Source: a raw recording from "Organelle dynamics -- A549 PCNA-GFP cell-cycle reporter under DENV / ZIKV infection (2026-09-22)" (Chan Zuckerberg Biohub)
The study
Live A549 human lung adenocarcinoma cells, endogenously tagged with PCNA-GFP, were filmed in 3D on the mantis label-free and light-sheet microscope, either uninfected or infected with Dengue or Zika virus at MOI 5 (70,000 cells seeded per well). PCNA-GFP is a cell-cycle reporter that marks DNA replication foci in S phase.

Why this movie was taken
It is one of 28 fields of the uninfected control, well C2, collected for comparison with infected wells C3 (Dengue) and C4 (Zika). Fields of one well can overlap and are not independent replicates. Left panel: PCNA-GFP fluorescence in white, a projection that may not span the cells' whole depth, reduced in size, at gamma 0.55 with fixed contrast; the brightest parts can saturate. Right panel: label-free phase of the same field, one plane only. 91 frames, 30 min apart, from 3 h to 48 h after the other wells were infected; these cells received no virus. Scale 0.227 µm per pixel. No correction for bleaching, drift or focus. Virtual-stain channels are not shown. The field was not chosen for what it shows and may be uneventful.

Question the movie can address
How do PCNA-GFP signal, cell shape and cell number behave over about two days without virus?

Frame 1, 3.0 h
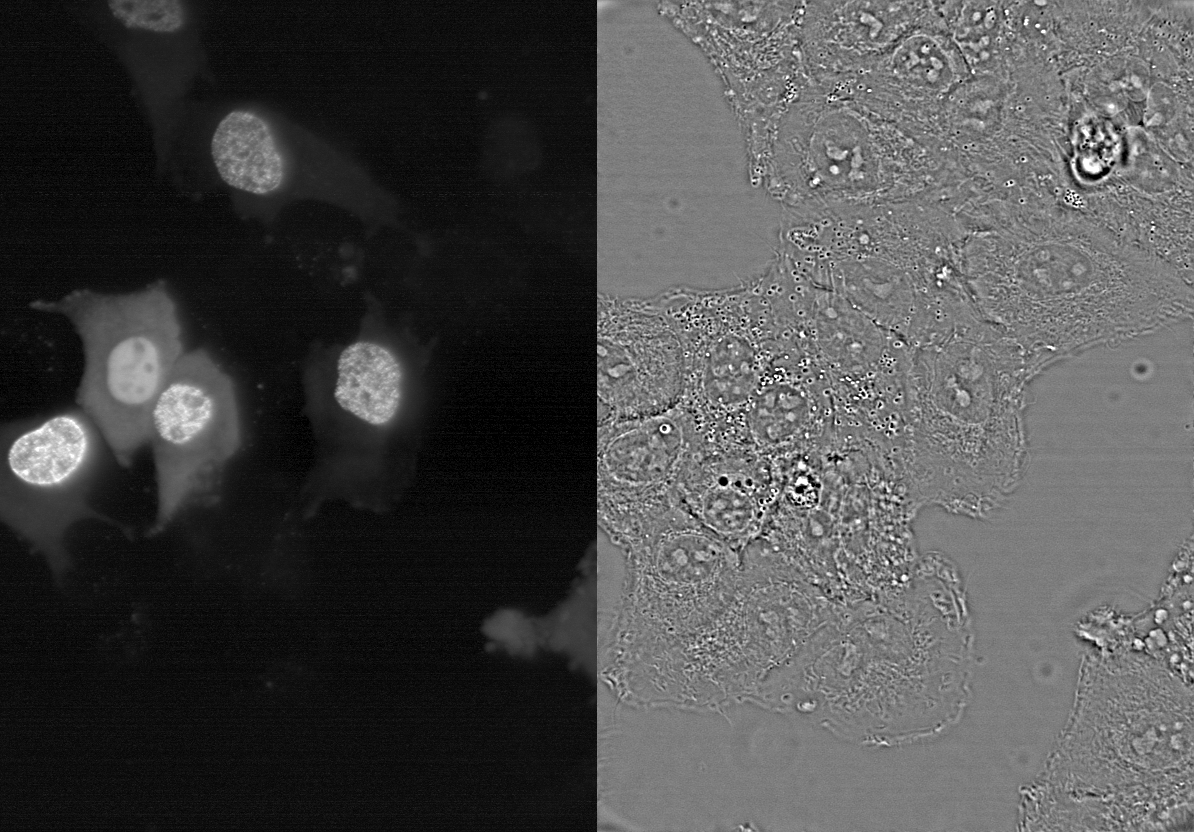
PCNA is the sliding clamp that encircles DNA and tethers polymerases at replication forks. Where many forks work together, clamps loaded onto DNA cluster into foci; outside S phase, most PCNA is dispersed through the nucleoplasm and excluded from nucleoli. The endogenous PCNA-GFP tag should therefore let these uninfected A549 cells reveal S-phase entry, exit and division over two days, a baseline for the Dengue and Zika wells.

At 3 h the labelled cells are out of step. Five nuclei, including one cut by the field edge, carry granular PCNA, consistent with active replication. The brightest has dense signal along its rim as well as inside, perhaps mid S, while the finer, more even grain in others would suit early S; one frame cannot settle the stage. Their neighbour has smooth nuclear PCNA with dark nucleolar gaps, so it is probably in G1 or G2, and its cytoplasm also holds considerable PCNA.

Phase shows many more cells than have clear GFP, so the reporter follows only a subset. Most are flat, with distinct nucleoli, and form a cohesive sheet with thin margins and open substrate to spread into. Some contain many droplets. The replicating cell that touches the smooth-nucleus neighbour holds a refractile cluster of vesicles, which leaves a gap in its cytoplasmic PCNA. One compact refractile body on the sheet may be a dead cell. No cell is clearly in mitosis.

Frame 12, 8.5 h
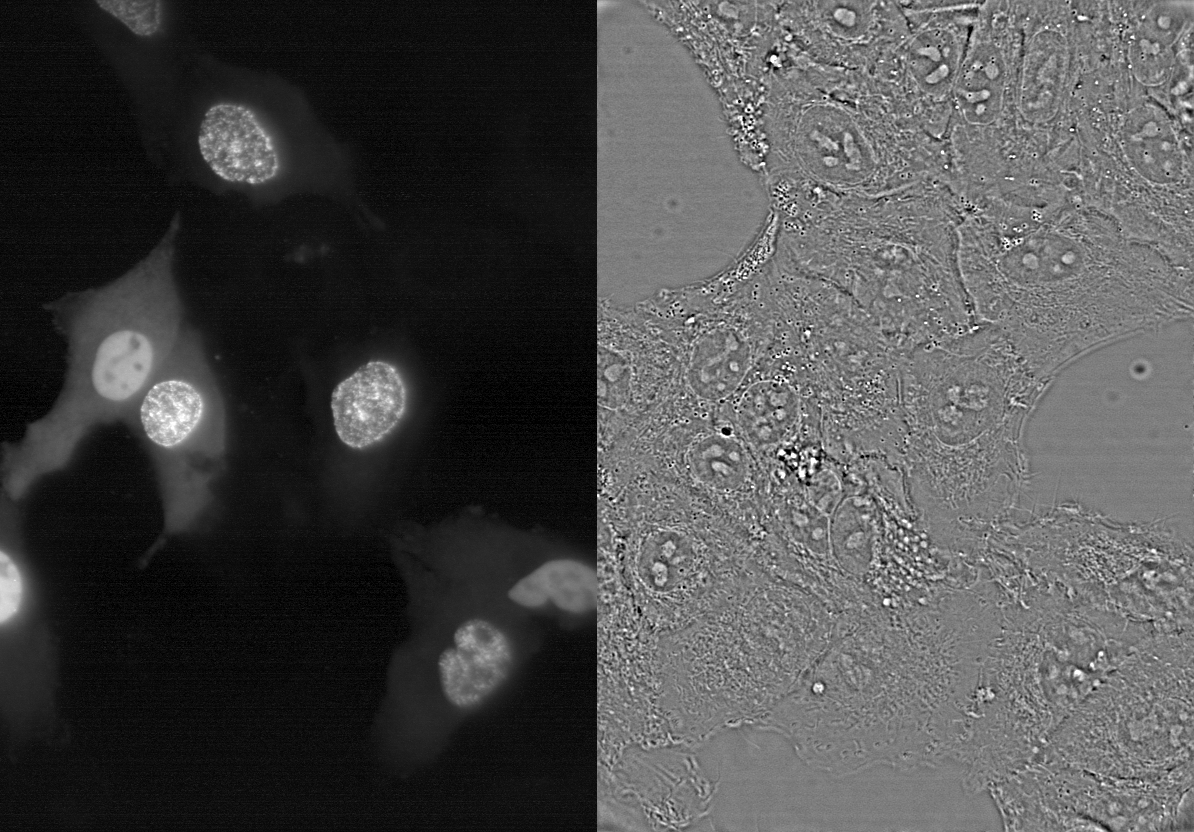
Replication is advancing on separate schedules, and the PCNA patterns now give it a direction. In the brightest nucleus, PCNA gathered into fewer, coarser foci through 7.5 h, then looked smooth by 8.5 h. This fits late S, when the remaining heterochromatin is copied, followed by clamp unloading and entry into G2, although the nucleus is now cut by the field edge and may be saturated. Three finer-grained nuclei developed sharper foci and more signal at the rim, supporting the earlier early-S reading and suggesting progress toward mid S.

A cell with a lobed nucleus migrated in with diffuse PCNA and acquired foci between about 6.5 and 8.5 h, so it probably crossed from G1 into S. The smooth-nucleus neighbour stayed focus-free for 5.5 h, making G1 more likely than G2, while extending a broad protrusion.

Incoming cells have met the sheet and closed part of the gap. I see no clear mitosis, so the added cells reflect migration.

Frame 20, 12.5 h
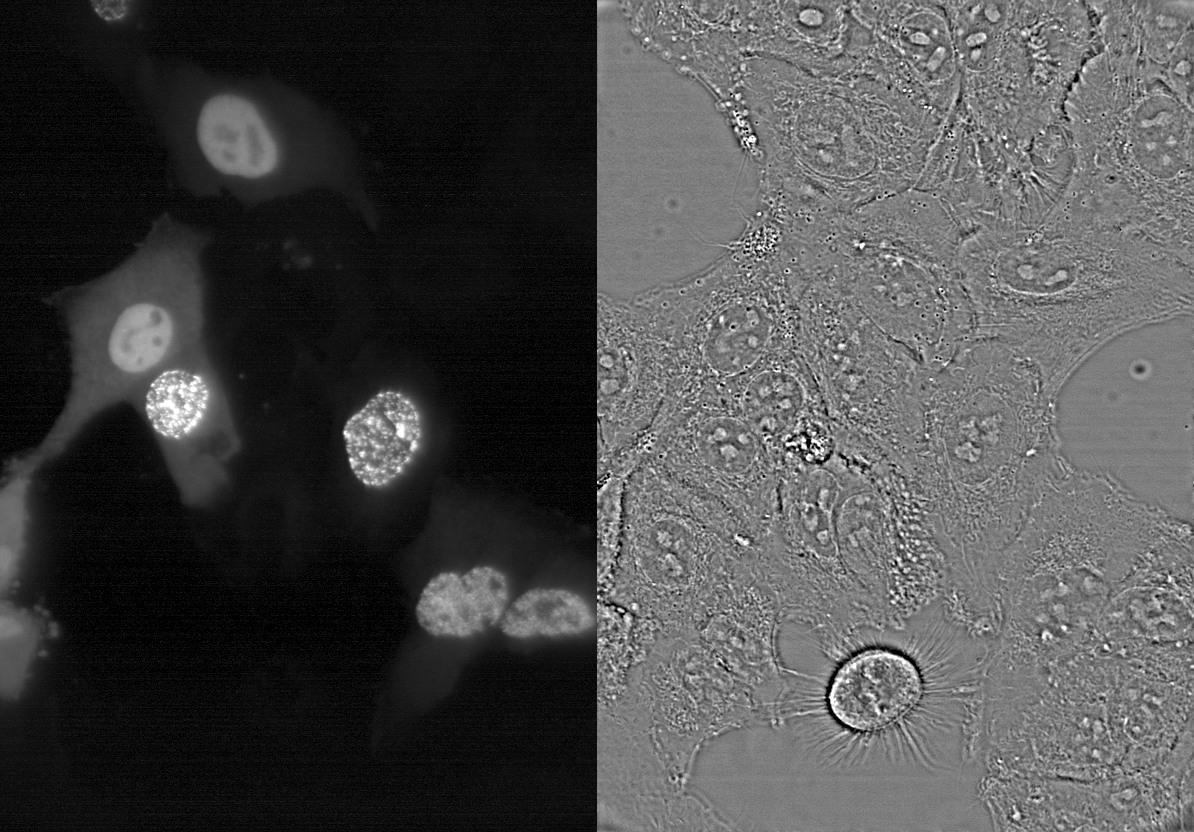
The population has begun dividing while labelled cells pass through S phase on separate schedules. The uppermost PCNA nucleus coarsened its foci by 10.5 h and was smooth by 11 h: the last forks finished, clamps unloaded and the cell probably entered G2. The right-edge cell did the reverse, turning from smooth to granular between 10.5 and 11 h, so it likely entered S. Two other nuclei now have fewer, brighter foci, some at the rim, fitting mid-to-late S; the lobed nucleus keeps a fine grain.

The bright left-edge cell divided. Its nucleus, smooth since about 8 h, was intact at 11 h; PCNA filled the whole cell at 11.5 h after envelope breakdown, and two dimmer bodies matched a rounded pair in phase by 12 h. That supports the earlier G2 reading and gives a G2 of about 3.5 hours.

Among cells without clear GFP, one rounded at 10 h, was a constricted pair by 10.5 h and had flattened by 11 h. A second rounded at 11 h and was two bodies by 11.5 h. Another has now rounded, probably for mitosis, with retraction fibres anchoring it to the substrate.

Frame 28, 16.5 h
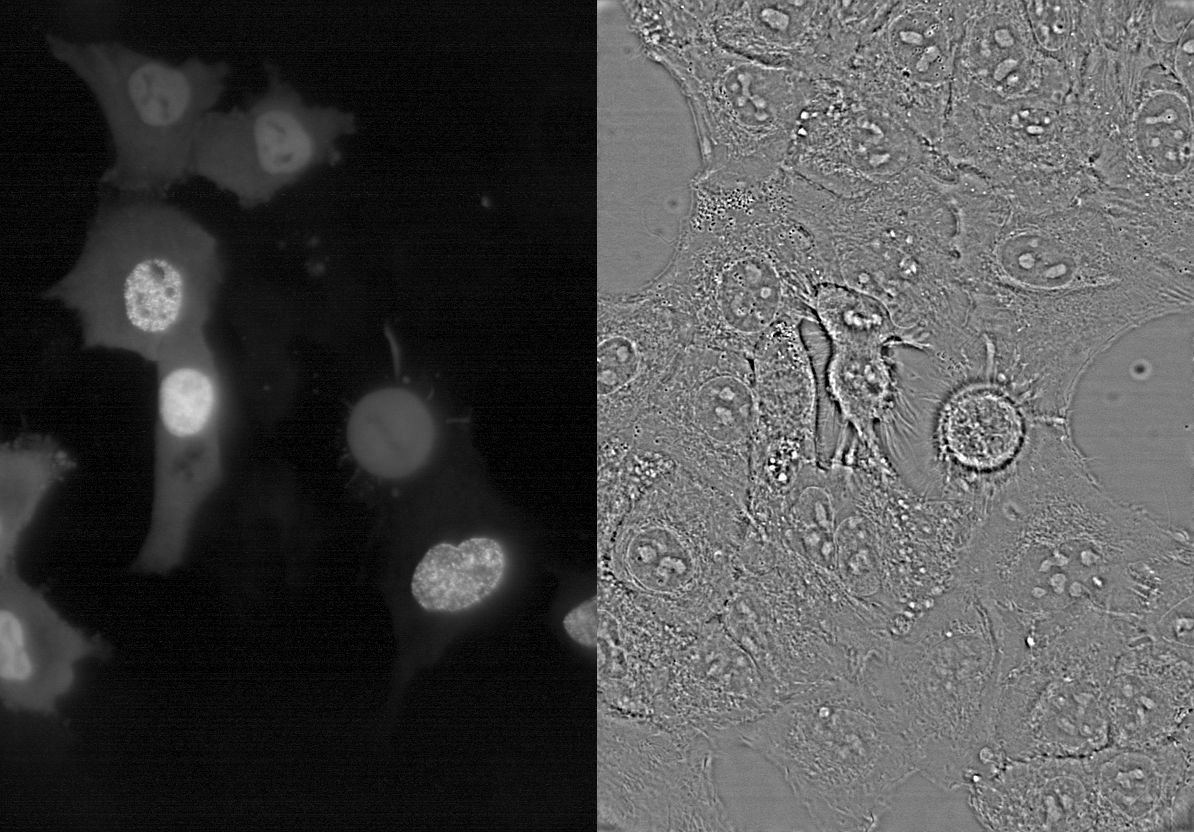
Two labelled cells have now gone from the end of replication into mitosis, supporting the reading of smooth nuclei after coarse foci as G2. The uppermost rounded at 13 h, about two hours after losing its foci, with PCNA spread cell-wide as expected after nuclear-envelope breakdown; by 13.5 h it had split into two daughters, now flat with dim, smooth nuclear PCNA that suits early G1. The central cell's coarse foci had dwindled by 14 h to a few specks, mostly at the rim and probably the last heterochromatin forks. It rounded between 16 and 16.5 h, and a faint dark bar is probably PCNA-free chromosomes on a metaphase plate.

The long-smooth neighbour gained its first foci at 13 h and many by 13.5 h, so it was indeed in G1. The cell touching it coarsened its foci, then lost them by 14.5 h, entering G2. The lobed nucleus is still replicating, at least eight hours in.

The rounded unlabelled cell divided by 13 h, and its daughters spread into the gap. Another has contracted into two joined bodies, possibly cytokinesis.

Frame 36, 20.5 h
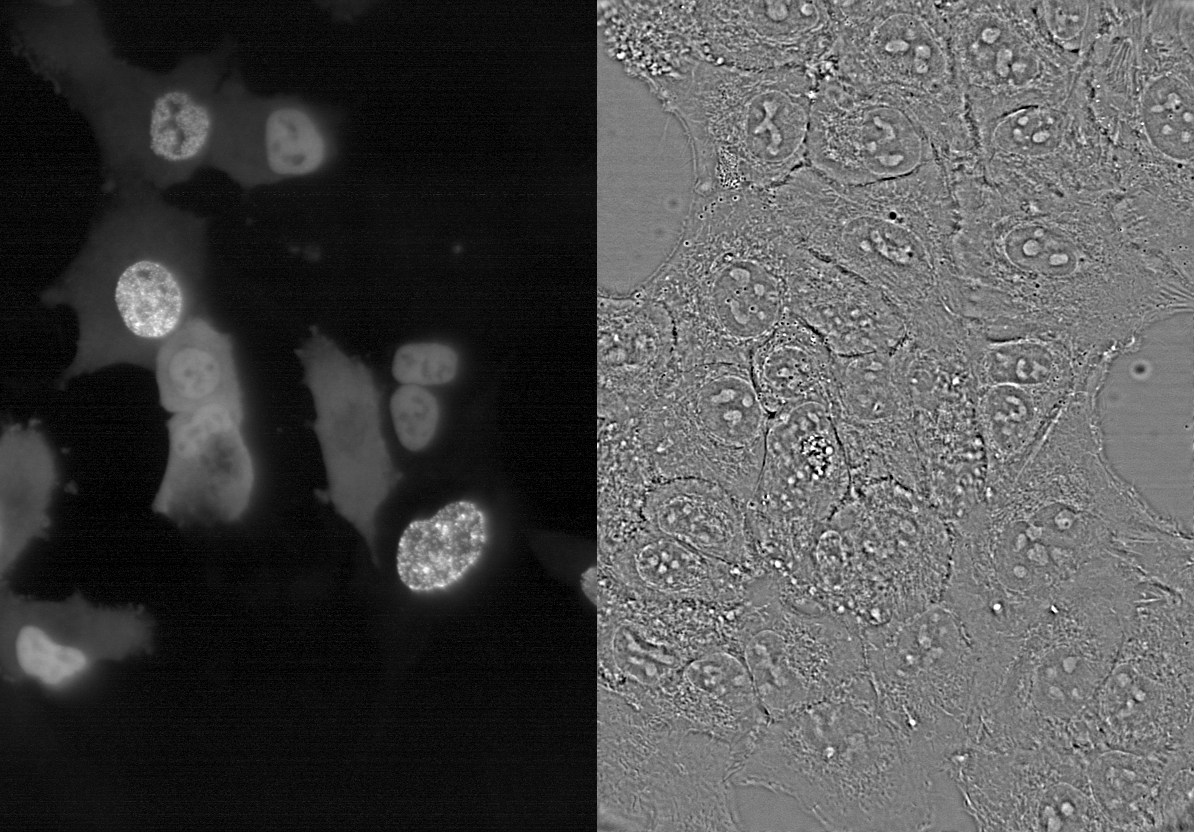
Two labelled cells completed mitosis, one apparently abnormally. The cell that lost its foci by 14.5 h rounded by 17 h with a dark metaphase bar and had split by 17.5 h, another G2 of about 2.5 hours. One daughter holds most of the mother's vesicle cluster, which matches a gap in its PCNA.

The central metaphase cell also cleaved by 17.5 h, with both halves blebbing. A faint dark bar, probably chromosomes, then lay in the lower half close to the neck, yet by 18 h that half had no nucleus, and by 19 h two PCNA-positive nuclei lay together in the other half. The elongated partner keeps diffuse PCNA and no clear nucleus in either channel. Probably one chromosome set slipped back across an unstable furrow, leaving a binucleate cell and an anucleate cytoplast; unequal pressure between the halves can destabilise a furrow in other cells (PMC8065111). A membrane between the nuclei or an out-of-focus nucleus could mislead. No virus is involved.

One upper daughter gained foci by 18.5 h, a G1 of only about 5 hours, while its sister stays smooth. The lobed nucleus finally coarsened its foci, suggesting mid-to-late S after 12 hours or more. An unlabelled cell at 19 h showed a metaphase plate and has since divided.

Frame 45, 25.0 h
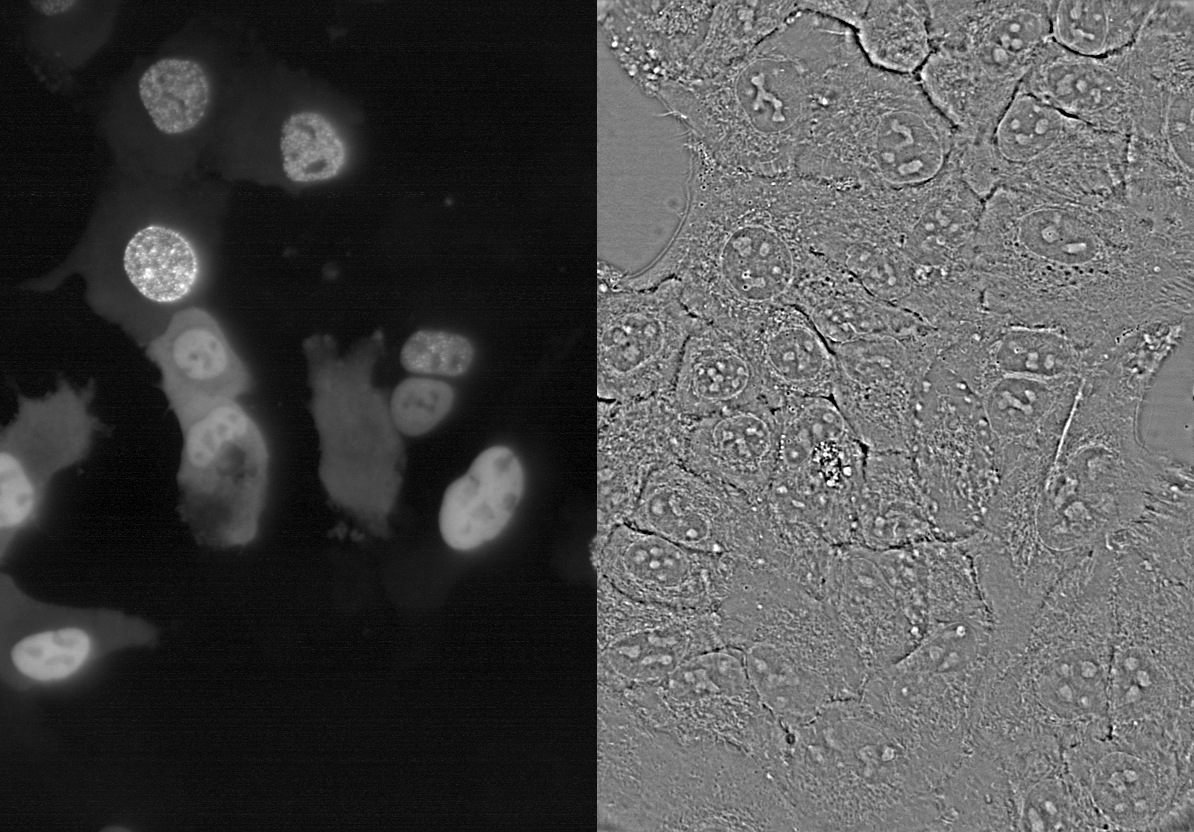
The lobed nucleus finally finished replicating: its PCNA gathered into a few bright foci by 22 h, dwindled to specks by 23 h and was smooth with dark nucleoli by 23.5 h, so it has probably entered G2. Its S phase lasted about 15.5 hours. The left-hand nucleus that began replicating at 13 h still carries foci, some at the rim, so a long S is not unique to the lobed one.

The second upper daughter gained foci by 21 h, about 2.5 hours after its sister, showing that G1 length can differ between sisters.

Of the paired nuclei from the odd division, one has foci at 25 h, where both were smooth half an hour earlier; its G1 was about 7.5 hours. Nuclei sharing cytoplasm usually enter S nearly together, but a lag this short cannot yet argue for or against a membrane between them. Their elongated partner still ruffles without a visible nucleus.

Unlabelled cells keep dividing: one rounded at 21 h and was two bodies by 21.5 h, and another showed a metaphase plate at 24 h and was a pair by 24.5 h. The sheet has also narrowed the right-hand gap.

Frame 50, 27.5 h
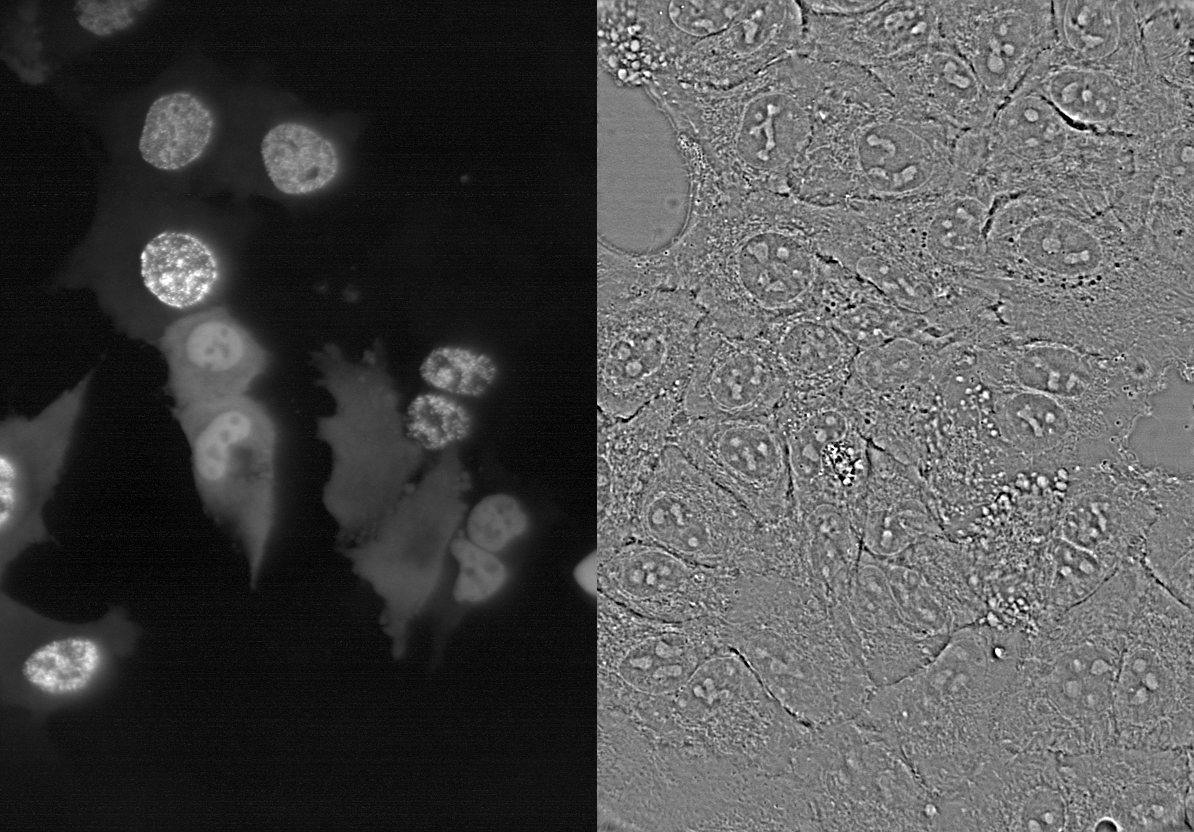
A second labelled cell has divided abnormally, much like the earlier central one. The lobed nucleus, after about 2.5 h of G2, gave way to a rounded cell by 26 h with PCNA spread cell-wide and a faint dark metaphase bar. By 26.5 h one side was heavily blebbed, and by 27 h two PCNA-positive nuclei lay together beside a spreading cytoplasmic piece with no visible nucleus. Chromosomes apparently segregated, but unbalanced cortical contraction probably squeezed cytoplasm out beyond the spindle, misplacing the furrow. Whether that piece is fully severed is unclear.

The second of the first paired nuclei gained foci by 25.5 h, within about half an hour of its partner, and both now replicate with similar patterns, favouring a shared cytoplasm.

The left-edge nucleus gained foci between 26 and 26.5 h and the lower-left one by 27 h, so both probably entered S. They are the two daughters of the 12 h division, so these sisters had similar G1 lengths, about 14 and 15 hours. The vesicle-bearing daughter and its sister remain smooth 10 h after division, suggesting a longer G1, while the long-replicating left-hand nucleus has coarser foci, fitting later S.

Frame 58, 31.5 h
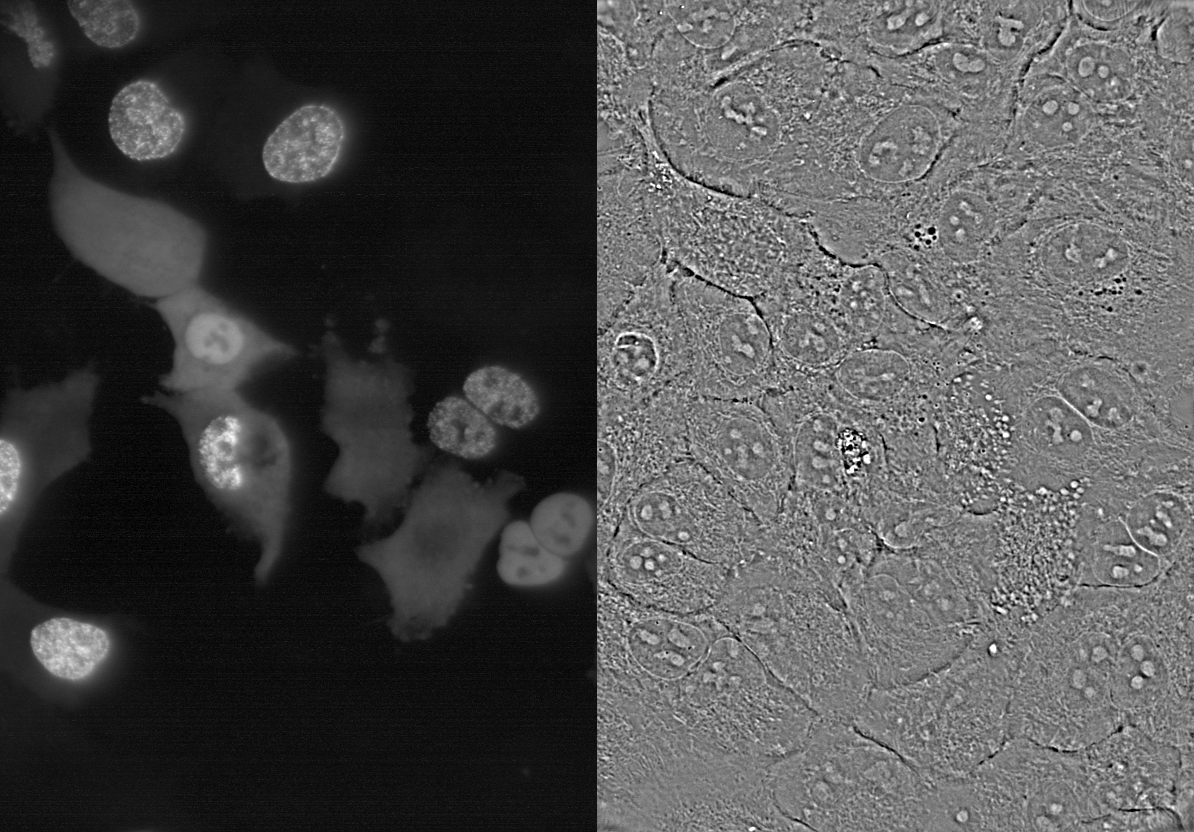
The left-hand cell with the long S phase finished replicating and entered mitosis almost at once. Its PCNA gathered into coarse, bright foci by 29.5 h, fell to a few dots by 30 h and was smooth around dark nucleoli by 30.5 h. By 31.5 h PCNA fills a contracting cell with no nuclear outline in phase, so the envelope has probably broken down. S lasted about 17.5 hours but G2 only about one, shorter than the earlier 2 to 3.5 hours.

The vesicle-bearing daughter gained foci between 30 and 31 h, ending a G1 of about 13 hours. Its sister remains smooth, so these sisters also differ. The upper sisters show sharper foci and rim signal, fitting mid S.

The first paired nuclei still replicate in step, supporting shared cytoplasm. Both apparently nucleus-free pieces stay spread, with PCNA diffuse.

An unlabelled left-edge cell's nucleus became compact with a bright rim by 28.5 h, but it keeps distinct nucleoli and the cell stays spread, so there is no clear sign of death. The sheet has closed the upper-left gap.

